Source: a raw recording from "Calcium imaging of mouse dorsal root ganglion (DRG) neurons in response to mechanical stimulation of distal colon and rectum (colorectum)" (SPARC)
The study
The authors keep DRGs (T12 to S1) connected to the colorectum ex vivo in warm Krebs solution, apply mechanical and chemical stimuli to the colorectum, and record which sensory neurons respond and in which ganglia.

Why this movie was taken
It is one of many recordings collected to map colorectal sensory neurons; nobody chose it for what it shows, and it may be uneventful. It shows the T12 ganglion of a male mouse, 23 weeks, zymosan group. VGLUT2 sensory neurons express GCaMP6f (brighter when calcium rises); widefield. The stimulus, read from the file name, is probably graded distension (steps from 15 to 60 mmHg); onset times are not recorded. Top: fluorescence as deposited, reduced in size. Bottom: same field, aligned, each spot's rise over its baseline relative to its surroundings (black none, white 4%), lightly smoothed in space and time. It hides changes shared by the whole field; focus shifts, movement or debris can light it up, and rings or crescents are probably dust. 175 frames, about 35 s (timed from this mouse's other recordings), one kept in 12, so brief events can be missed. Scale not recorded. Only a small share of neurons serve the colon.

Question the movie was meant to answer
Do any neurons in this ganglion change their calcium signal during the recording, and if so where and when?

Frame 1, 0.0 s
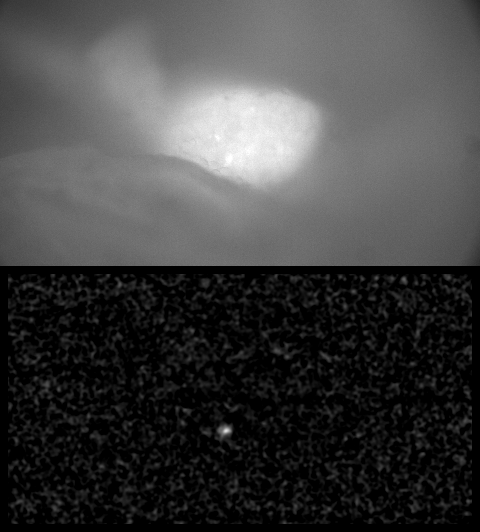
The T12 ganglion holds the cell bodies of spinal sensory neurons, each with one axon branch running to the periphery and another into the spinal cord. Here it appears as the bright oval, packed with VGLUT2 neurons whose resting GCaMP6f glow merges in widefield; the dimmer tissue running off one end is probably nerve or root. When distension stretches the colorectal wall, mechanosensitive endings depolarise and fire. Spikes reaching the soma open voltage-gated calcium channels, so GCaMP6f brightens within a fraction of a second and fades more slowly as calcium is pumped out or buffered. The experiment asks which somata report this graded stretch. Few should, since most T12 neurons serve skin, muscle or other viscera. Zymosan in the colon is used in other work to sensitise such afferents, but one recording cannot test that.

The ganglion is quiet except at one compact, roughly soma-sized spot near its lower margin, beside or at one of its brightest cells, which already sits above its baseline. That neuron probably has raised calcium as recording starts, from spontaneous firing or an earlier stimulus, although a small focus shift at such a bright cell could look alike. A decay over the next seconds would favour a calcium transient. The remaining faint mottling is noise, with no other neuron clearly active.

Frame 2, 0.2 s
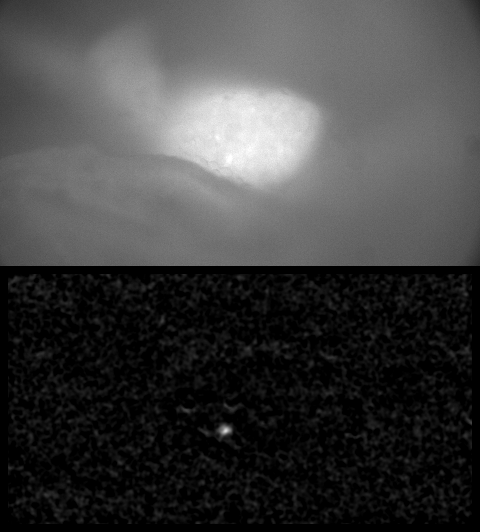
The neuron at the ganglion's lower margin still holds its raised calcium signal, with no loss over 0.2 s. That is too short to test the decay I proposed: in a similar ex vivo preparation GCaMP6f takes about 1 to 2 s to return to baseline in DRG somata (PMC6513768), and continued firing would hold it up for longer. The spot is compact, about as wide as one soma, and lies on the flank of the ganglion's brightest cell, so it is probably a neighbouring neuron that touches that cell.

Two matching thin arcs have become visible in the ganglion away from this neuron, with short lines along the lower-margin cell borders. The arcs share one shape, as dust on the optics would when the tissue moves slightly, and none of these marks fills a cell body, so they are probably not newly active neurons. Slight movement could also add to a spot so close to a bright cell, so its calcium origin remains probable rather than settled. No second neuron has joined it, and nothing here indicates that distension has begun.

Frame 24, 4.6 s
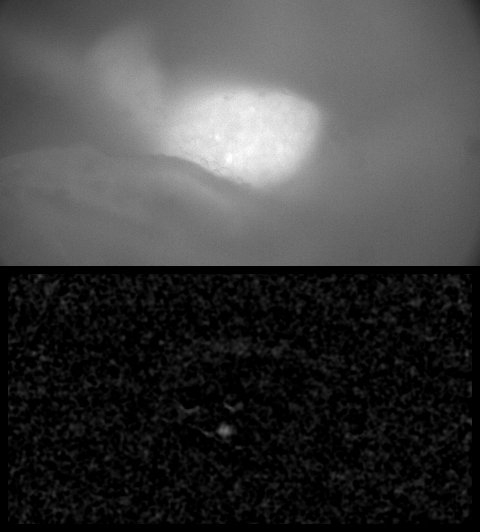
The neuron at the ganglion's lower margin raises its calcium a little further, in two waves, and then begins to recover. Its signal climbs to a peak near 1.2 s, sags by about a quarter by 2.2 s, rises again to a smaller peak near 3.2 s, and falls to a little under half of the first peak by 4.6 s. Two uneven peaks suggest separate bursts of spikes, the second adding calcium before the first load had been cleared. The brightest cell, which touches it, and another bright cell nearby keep a steady glow, and the dust arcs stay much the same. Movement or a focus change should have altered these too, so a calcium transient is now well favoured.

The fall takes seconds, longer than the 1 to 2 s GCaMP6f usually needs in DRG somata (PMC6513768). Probably the neuron kept firing at a declining rate, or pumps and mitochondria were slowly clearing a large calcium load. The frames cannot separate these.

No second soma lights up. The faint haze near the upper margin is diffuse and barely above noise. This cell was already active when recording began, and its trigger is unknown.

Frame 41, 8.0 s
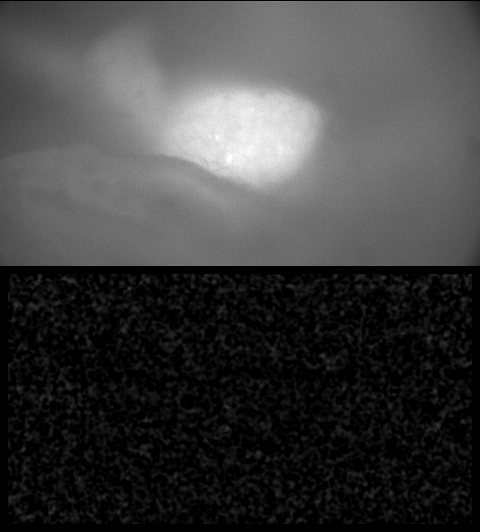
The neuron at the ganglion's lower margin continues to clear its calcium and is close to rest. After a short plateau near 5 s its signal falls steadily, through about a fifth of its peak by 6.8 s, leaving only a small remainder at 8.0 s. A smooth fall after 3.2 s suits slowing or stopped firing while pumps and buffers bring cytosolic calcium down.

The tissue shifts slightly at about 7.8 s, by roughly a seventh of a soma's width, and the dust arcs fade around that time. By then the neuron had already lost most of its signal, and the brightest cell touching it keeps its glow throughout, so the shift does not explain the decline. A calcium transient remains the better reading, although its onset was not recorded.

No other soma brightens. The small shift might be the first sign of the colon filling and pulling on the attached nerve, but on its own it could equally be bath movement.

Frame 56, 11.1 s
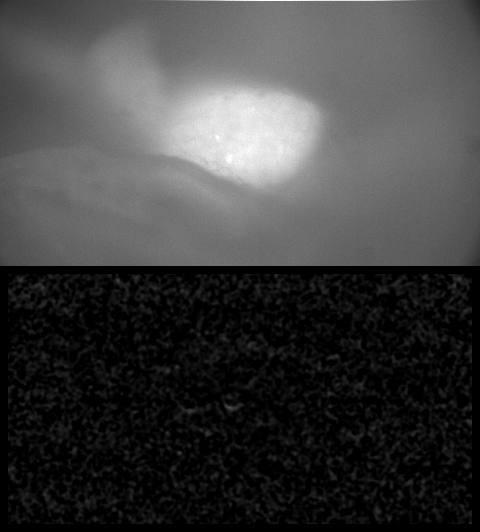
The ganglion's neurons stay at rest while the tissue holds a slightly displaced position and then returns. The lower-margin neuron loses its last trace of signal by about 9 s and does not rise again, so it has not fired strongly enough since to rebuild a detectable calcium load. No other soma brightens.

The displacement that began at 7.8 s ends at 10.9 s, and by 11.1 s the pair of thin arcs seen in the first seconds is visible again in the same places. These arcs lie in the ganglion well away from the lower-margin neuron, and both have the same shape, so they fit fixed dust rather than calcium, which should fill a whole soma. The tissue is now back where it was during this neuron's early signal, yet the neuron stays dark. Tissue position alone therefore did not create that signal, which strengthens the case for a calcium transient.

The shift could be the colon pulling on its nerve during a first, mild distension step. A second distension recording of this ganglion shows a similar brief shift at nearly this time, and two recordings with flow along the lining instead show none, so bath movement is less likely.

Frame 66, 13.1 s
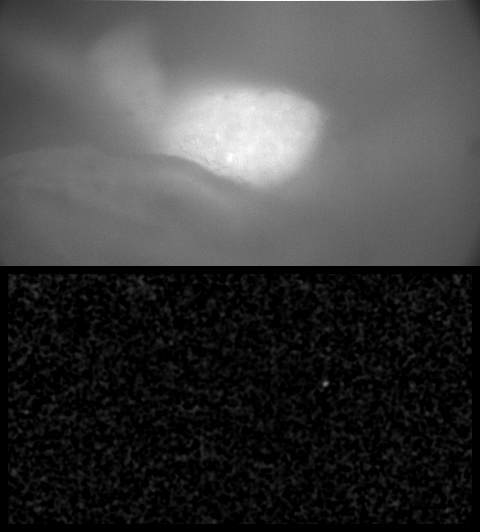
A small spot at the ganglion's far end, opposite the nerve-like tissue, is the first new candidate for an active neuron. It is absent at 12.1 s, appears by 12.5 s, is clear at 12.7 s and is still there at 13.1 s. If a neuron fired here, calcium entering through voltage-gated channels would produce such a rise within a few tenths of a second. The spot is compact, stays in place and outlasts the arcs, so it differs from the dust marks. However, it lies right at the ganglion's edge and seems small for a soma, so drifting debris or a local edge shift remains possible. Seconds of smooth decay in place would favour calcium.

The lower-margin neuron shows no whole-soma rise. The paired arcs, which lie away from it, strengthen to about 12 s and then fade by 13.1 s, while the tissue otherwise stays in its resting position. The candidate therefore appears more than a second after the tissue returned at 10.9 s, so that return does not explain it. One candidate cannot show that distension is acting.

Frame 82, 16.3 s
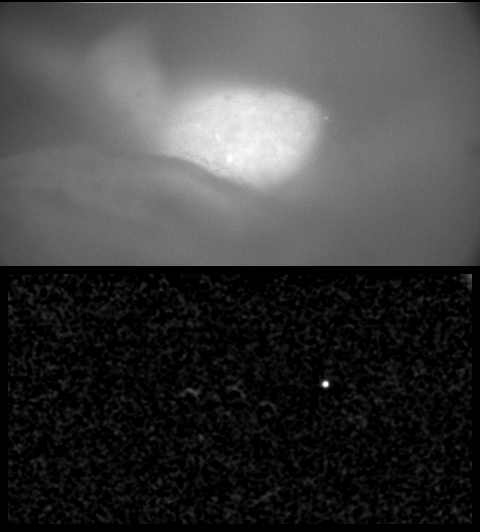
No neuron inside the ganglion clearly raises its calcium in this interval, and the lower-margin neuron stays at baseline. The small spot at the far end had almost gone by 13.7 s and was lost in noise soon after 14.1 s. It stays absent through 15.7 s, then returns far brighter at 16.3 s in the same place.

The raw image now shows it as a sharp speck just outside the ganglion's edge, only about a third as wide as the bright somata. That is small for a DRG cell body, so a thin process, a small outlying cell or a fluorescent fragment are all possible. GCaMP6f can rise this quickly, and a weak transient can fade within a second.

The tissue shifts again at about 14.1 s and stays displaced, creeping slightly further by 16.3 s, when faint caps of dust appear in the ganglion. The speck brightens about two seconds after that shift, so the shift alone does not explain it, though a slight focus change could still contribute. If the colon is being distended again and is pulling on the nerve, no soma in view responds.

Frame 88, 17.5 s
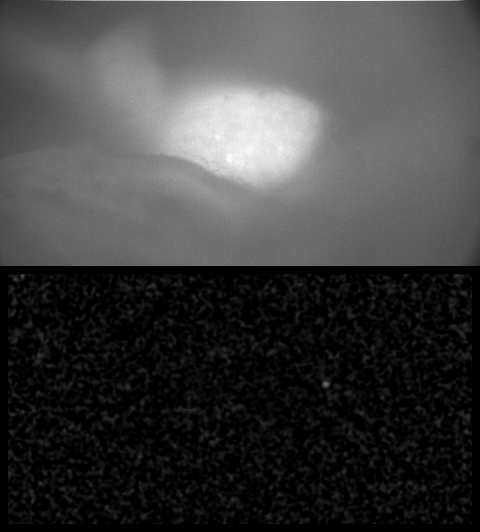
No neuron inside the ganglion raises its calcium over this interval, and the lower-margin neuron stays at baseline. The speck just beyond the far end stays near its brightest until about 16.5 to 16.7 s, then fades in place to a faint trace by 17.5 s.

A fall lasting roughly a second, without drifting, is close to the decay I said at 13.1 s would favour calcium, and GCaMP6f can fade this quickly after a short burst. Most of the fall happens while the tissue is still displaced; the tissue returns only at 17.5 s, when the faint dust caps vanish. The return therefore did not carry the speck out of focus. Nor does the speck spread into a blur as it dims. Both points favour calcium in a small outlying neuron or process, but the speck lacks the resting glow of the ganglion's somata, and a fragment turning or tilting could also dim without blurring.

The displacement that began at 14.1 s has lasted a little over 3 s. If it marks the colon being distended, none of the somata in view reports it.

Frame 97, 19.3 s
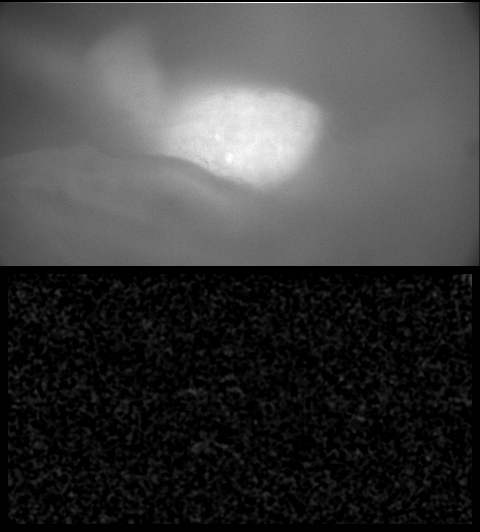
The ganglion's neurons stay at rest as the tissue is displaced once more. None shows a rise filling its soma, and the lower-margin neuron remains at baseline.

Between 17.5 and 19.1 s the tissue sits in its resting position, with two matching dust crescents visible within the ganglion from 17.7 to 18.9 s. At 19.3 s it jumps by about a quarter of a soma's width within 0.2 s, and faint arcs appear on the opposite side of the same two places. Independent neurons are unlikely to produce such matched one-sided shapes that flip together. The jump is larger than the initial shifts at 7.8 and 14.1 s, as expected if the colon is being filled to rising pressures and pulls on the nerve. A second distension recording of this ganglion jumps at nearly the same time, and recordings with flow along the lining do not, which supports that reading.

The speck beyond the far end brightens slightly at 17.7 s, fades at 18.1 s and is only a trace by 18.5 s, while the tissue is at rest and the crescents persist. This brief flare follows the tissue's return by about 0.2 s, so either calcium or a fragment disturbed by the return could explain it.

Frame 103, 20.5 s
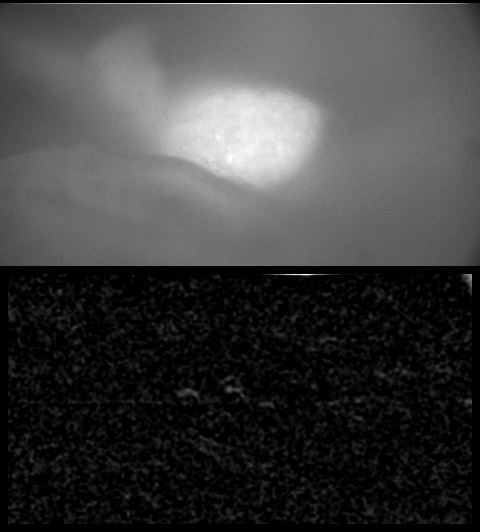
No neuron in the ganglion shows a rise filling its soma, and the lower-margin neuron stays at baseline, so still no cell is firing hard enough to build a detectable calcium load. The speck beyond the far end does not return.

The tissue creeps further in the direction of the 19.3 s jump. The paired arcs strengthen by about 20 s and persist, with a weaker third one nearby, while the signal along the lower-margin cell borders thins. A straight line across the field and the brightening frame edge also emerge; these cannot be cells and fit a camera pattern exposed as alignment follows moving tissue. This strengthens the fixed-dust reading of the arcs.

A quick jump followed by slow creep is what a soft tube does when pressure steps up and its wall then yields, so the colon filling and pulling on the attached nerve is the likeliest cause. If so, stretch-sensitive endings are being loaded now, and the silence of these somata suggests that few or none of the neurons in view serve that part of the colon, or that they fire too little to be seen.

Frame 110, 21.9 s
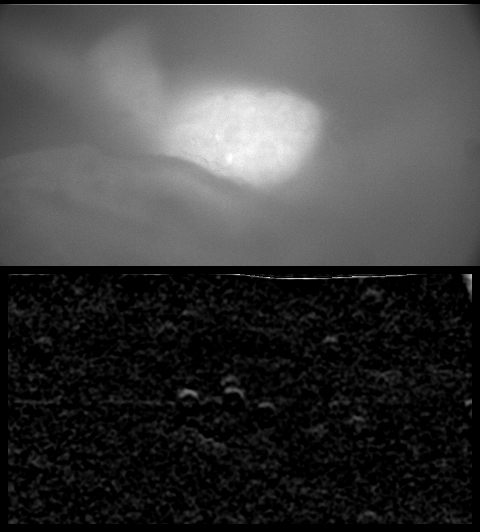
The ganglion's neurons remain at rest. No soma fills with signal, and the lower-margin neuron stays at baseline, so any distension applied by now has not driven a detectable calcium load in the T12 cells in view.

The tissue keeps creeping the same way and reaches its furthest position at about 21.9 s, as the exposed frame edge widens. The arcs inside the ganglion sharpen together, and similar small caps appear from about 21.3 s well outside it, where there is no packed soma layer. Neurons cannot explain one shape repeated both on and off the ganglion, which makes fixed dust the much stronger reading for all of them. The faint lines along the lower-margin cell borders also persist or strengthen slightly, as expected from displaced tissue rather than firing.

The slowing creep fits a colon wall yielding under held pressure and pulling through the nerve better than random bath movement, though no pressure trace confirms it. A weak response beneath this movement could still be missed.

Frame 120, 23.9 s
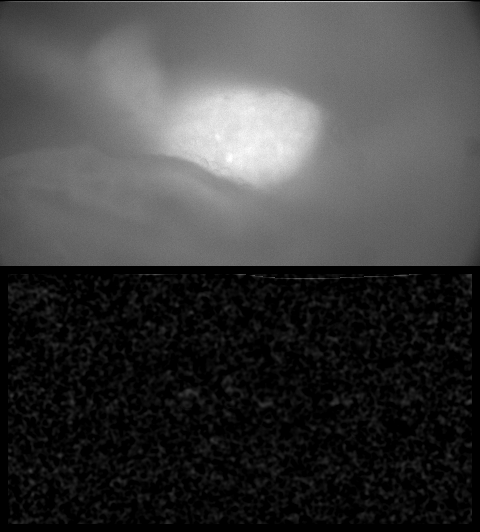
The ganglion's neurons stay at rest while the tissue around them holds its displaced position and then springs back. From 21.9 to 23.5 s the arcs keep their places on and off the ganglion, and the line along the lower-margin cell borders lengthens slightly by 23.3 s. By 23.9 s nearly all of these have gone together, the exposed frame edge has shrunk and those cell outlines look a little crisper. GCaMP6f in separate somata would fade at different rates, and there are no packed somata off the ganglion, so this shared loss strongly supports fixed dust and movement.

The displacement has lasted about 4.6 s, from the jump at 19.3 s to a release within about 0.4 s. That is close to the 5 s pressure steps used in a similar preparation (PMC6513768), and another distension recording of this ganglion releases at nearly the same time. The movement therefore probably marks one step of colon distension and its release, although no pressure was recorded. With the artefacts gone, no soma, including the lower-margin neuron, shows a rise that they had been masking, so this step has no detectable responder here.

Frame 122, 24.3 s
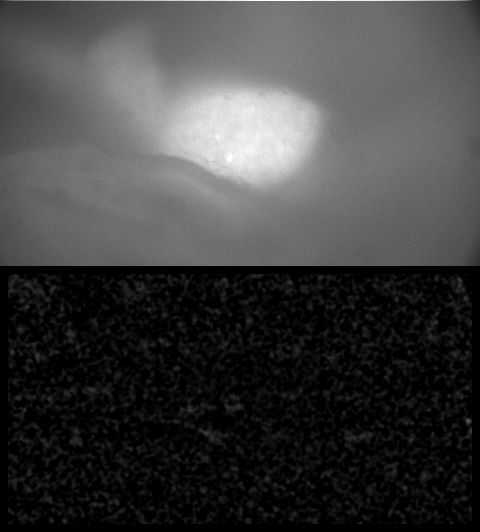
The ganglion's neurons stay at rest as the tissue finishes returning to its usual position. No soma fills with signal by 24.3 s. The lower-margin neuron remains at baseline even though the bright cell touching it and the nearby cell borders are about as sharp as at 23.9 s, so lost focus is unlikely to be hiding a strong response there.

The only structured signal is a faint line that emerges by 24.3 s along the boundary between the ganglion's lower margin and the adjoining tissue fold. It barely exceeds the noise and follows an edge rather than a cell body, so it probably reflects a small residual shift. If the rebound is the colon being released from pressure, it has not been followed by any detectable calcium rise, although 0.4 s is a short wait and a few spikes could go unnoticed.

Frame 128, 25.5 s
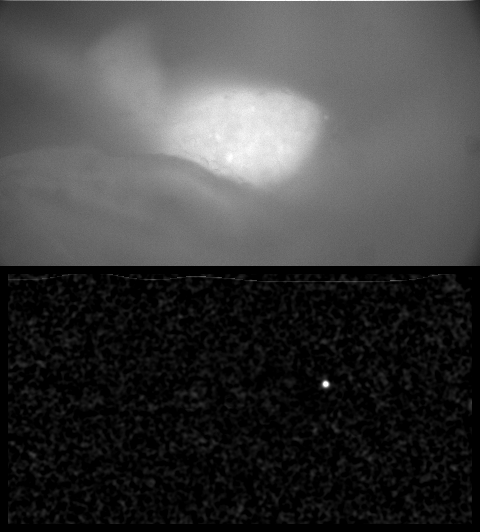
A small structure just beyond the ganglion's far end flares again, with a course that could be calcium. The speck is absent at 24.5 s, faint at 24.7 s, clear by 24.9 s and strong from 25.1 to 25.5 s, and it is again visible in the raw image. Such a rise over a few tenths of a second fits GCaMP6f filling with calcium during a burst of spikes.

It returns to the same place beside the ganglion after the large shift and rebound, so it is probably attached to the tissue rather than drifting debris. It starts after the tissue has come to rest and stays bright at 25.5 s when the faint paired arcs vanish, so shared movement explains it poorly. A small outlying neuron or process firing intermittently is plausible, though an attached fragment rocking through focus is not excluded.

Somata inside the ganglion, including the lower-margin neuron, stay at baseline. The flare begins between displacements, when the colon is probably slack, and the same structure also flares in a recording of this ganglion with flow along the lining instead of distension. It is therefore unlikely to be driven by colon stretch.

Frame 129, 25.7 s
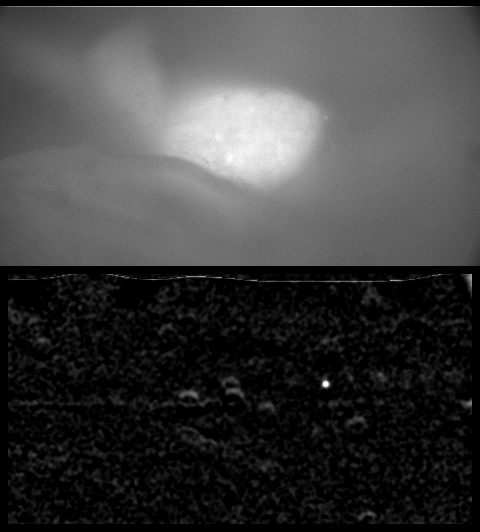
The ganglion is suddenly displaced again, while its neurons stay at rest. Between 25.5 and 25.7 s the tissue jumps by well over half a soma's width, the largest jump so far, and the neighbouring tissue fold moves with it. Matching dust caps return together, inside the ganglion and well beyond it, with faint lines along the lower-margin cell borders. No soma, including the lower-margin neuron, fills with signal. Four displacements have now begun at 7.8, 14.1, 19.3 and 25.7 s, each larger than the last, much as four rising pressure steps in the colon would pull on the nerve. This one is therefore probably the strongest distension step, although the pressure itself was not recorded.

The small structure beyond the far end stays bright and keeps its position relative to the ganglion through the jump, so it is very probably attached to the tissue. Its flare began about 1 s earlier, so this jump did not cause it. A small outlying neuron or process holding raised calcium remains plausible, but sideways movement need not change focus, so an attached fragment is still possible. Its fading will be more informative.

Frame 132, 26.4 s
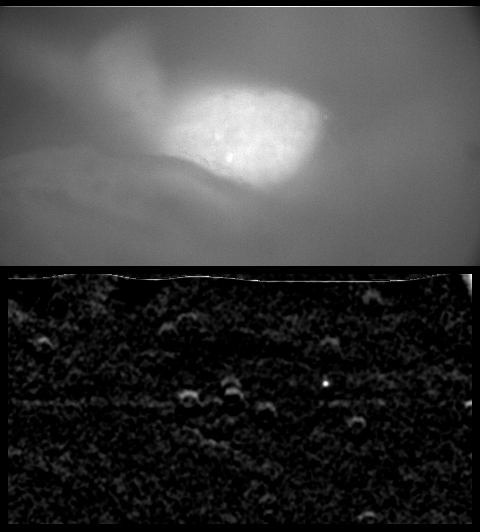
The small structure beyond the ganglion's far end is now losing its signal, as a neuron or process would when firing slows and calcium is pumped out. It stays bright at 25.9 s, shrinks slightly by 26.1 s and is clearly smaller and weaker at 26.4 s, and it also dims in the raw image. The real fall may have begun earlier, because its centre saturates the display.

This fading was the test I set at 25.7 s. The tissue stays displaced throughout, with the matching caps on and off the ganglion holding or strengthening, so the decline does not follow the sideways movement. A rise over a few tenths of a second and a fall beginning about a second later modestly favour an intermittent calcium event, but an attached fragment tilting out of focus could follow the same course.

Inside the ganglion no soma fills with signal, including the lower-margin neuron, so there is still no detectable response to distension.

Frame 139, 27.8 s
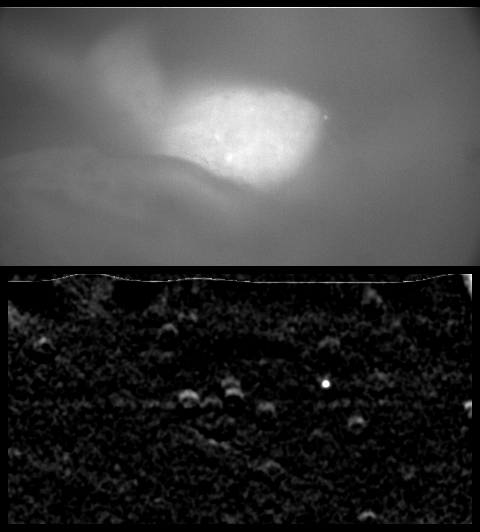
The small structure beyond the ganglion's far end finishes one flare and begins another, as an intermittently firing neuron or process would. Its signal falls to a faint trace by 27.0 s, then returns in the same place at 27.4 s and is strong by 27.6 to 27.8 s, when it is sharp again in the raw image. A fall over about a second and a rise within half a second suit GCaMP6f following calcium clearance and then a fresh burst.

The tissue stays displaced throughout, and the matching caps change little, so sideways movement does not explain this cycle. The structure also dims without visibly spreading into a blur, which weakly favours calcium over defocus. Still, it is small for a soma and lacks a clear resting glow, so an attached fragment rocking in the bath flow could also flash repeatedly.

No soma inside the ganglion fills with signal, including the lower-margin neuron. Irregular flares at one outlying spot, without stimulus times, do not show a distension response.

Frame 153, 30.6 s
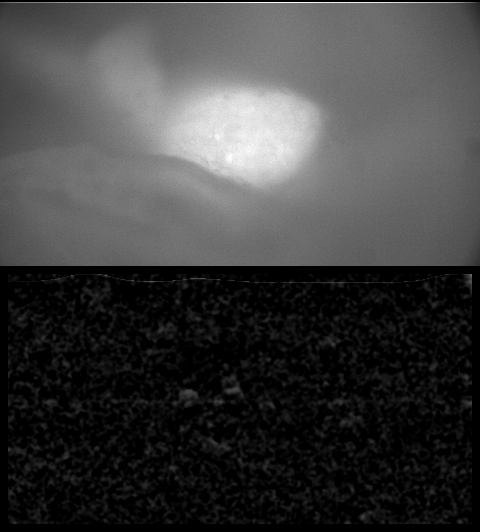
The small structure beyond the ganglion's far end loses its signal again, more slowly than in the previous flare. It stays strong to 28.4 s, declines unevenly through 29.6 s and is only a faint trace from 30.2 to 30.6 s. A rise of about 0.4 s followed by a fall of about 2 s suits GCaMP6f in a neuron or process whose firing tapers off while pumps clear its calcium. The fading is nearly complete while the tissue is still displaced, so the return did not cause it. The ganglion's lower-margin outlines also keep the same sharpness from about 26 to 30 s while this structure fades, flares and fades again, so a focus change of the whole tissue does not explain it. An attached fragment moving on its own remains possible.

The ganglion then springs most of the way back by 30.6 s, and the caps on and off it collapse together. This displacement lasted about 4.9 s, again close to the 5 s pressure steps of a similar preparation (PMC6513768), so it probably spans the strongest distension step. No soma inside the ganglion fills with signal during it or at its release, and the lower-margin neuron stays at baseline.

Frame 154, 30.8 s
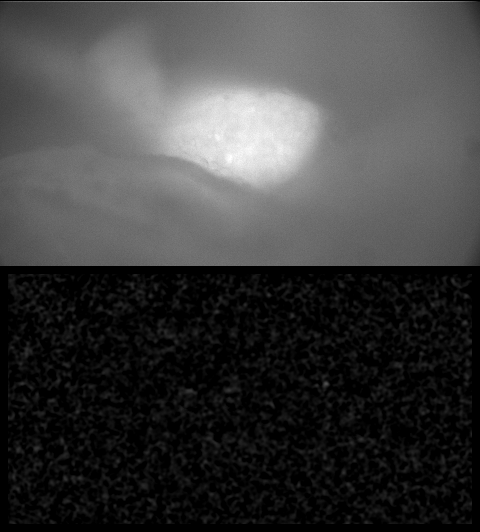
The ganglion's neurons stay at rest as the tissue continues to spring back. The caps, the line along the lower-margin border and the exposed frame edge fade further within 0.2 s, though a small displacement remains. No soma shows a rise, including the lower-margin neuron, and the bright cell touching it stays about as sharp. If this return marks the colon being released from its strongest pressure, it has not been followed by a visible burst of firing, though 0.2 s is short for GCaMP6f to report a few spikes.

The only hint of new activity is a faint point just beyond the ganglion's far end, at or very near where the outlying structure flared. It barely exceeds the noise in this one frame and has no clear counterpart in the raw image, so it is not yet an event. If it grows over the next few tenths of a second, the structure may be starting another cycle, either renewed calcium entry in a small neuron or process, or an attached fragment returning to focus after the rebound.

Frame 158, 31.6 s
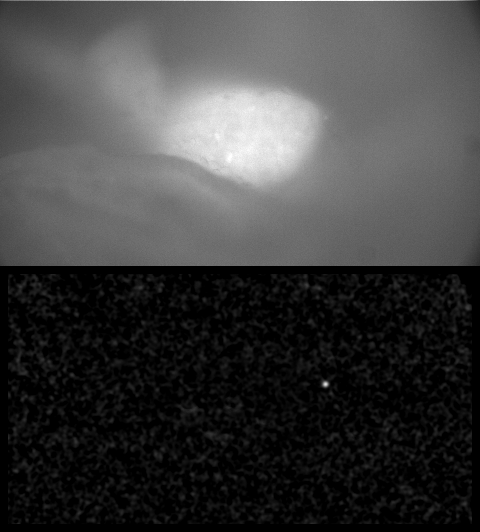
The small structure beyond the ganglion's far end has started another flare, so the faint point at 30.8 s was a real onset. It is clear by 31.0 s, strengthens to about 31.2 to 31.4 s and holds at 31.6 s, when it is again a distinct speck in the raw image. If it is a small neuron or process, a new burst of spikes is probably letting calcium in faster than pumps remove it.

The tissue completes the last small part of its return at about 31.2 s and is then still, and the lower-margin cell outlines remain about as sharp. A focus change of the whole ganglion therefore explains the flare poorly, though a loosely attached fragment could move alone. This flare, like the one near 24.7 s, begins within about a second of a rebound, so tissue movement might trigger firing or rock a fragment; the 27.4 s flare had no such rebound.

The flare begins as the probable last distension step ends, so it does not look like a response to stretch itself. Somata inside the ganglion, including the lower-margin neuron, stay at baseline, and there is still no identifiable distension response.

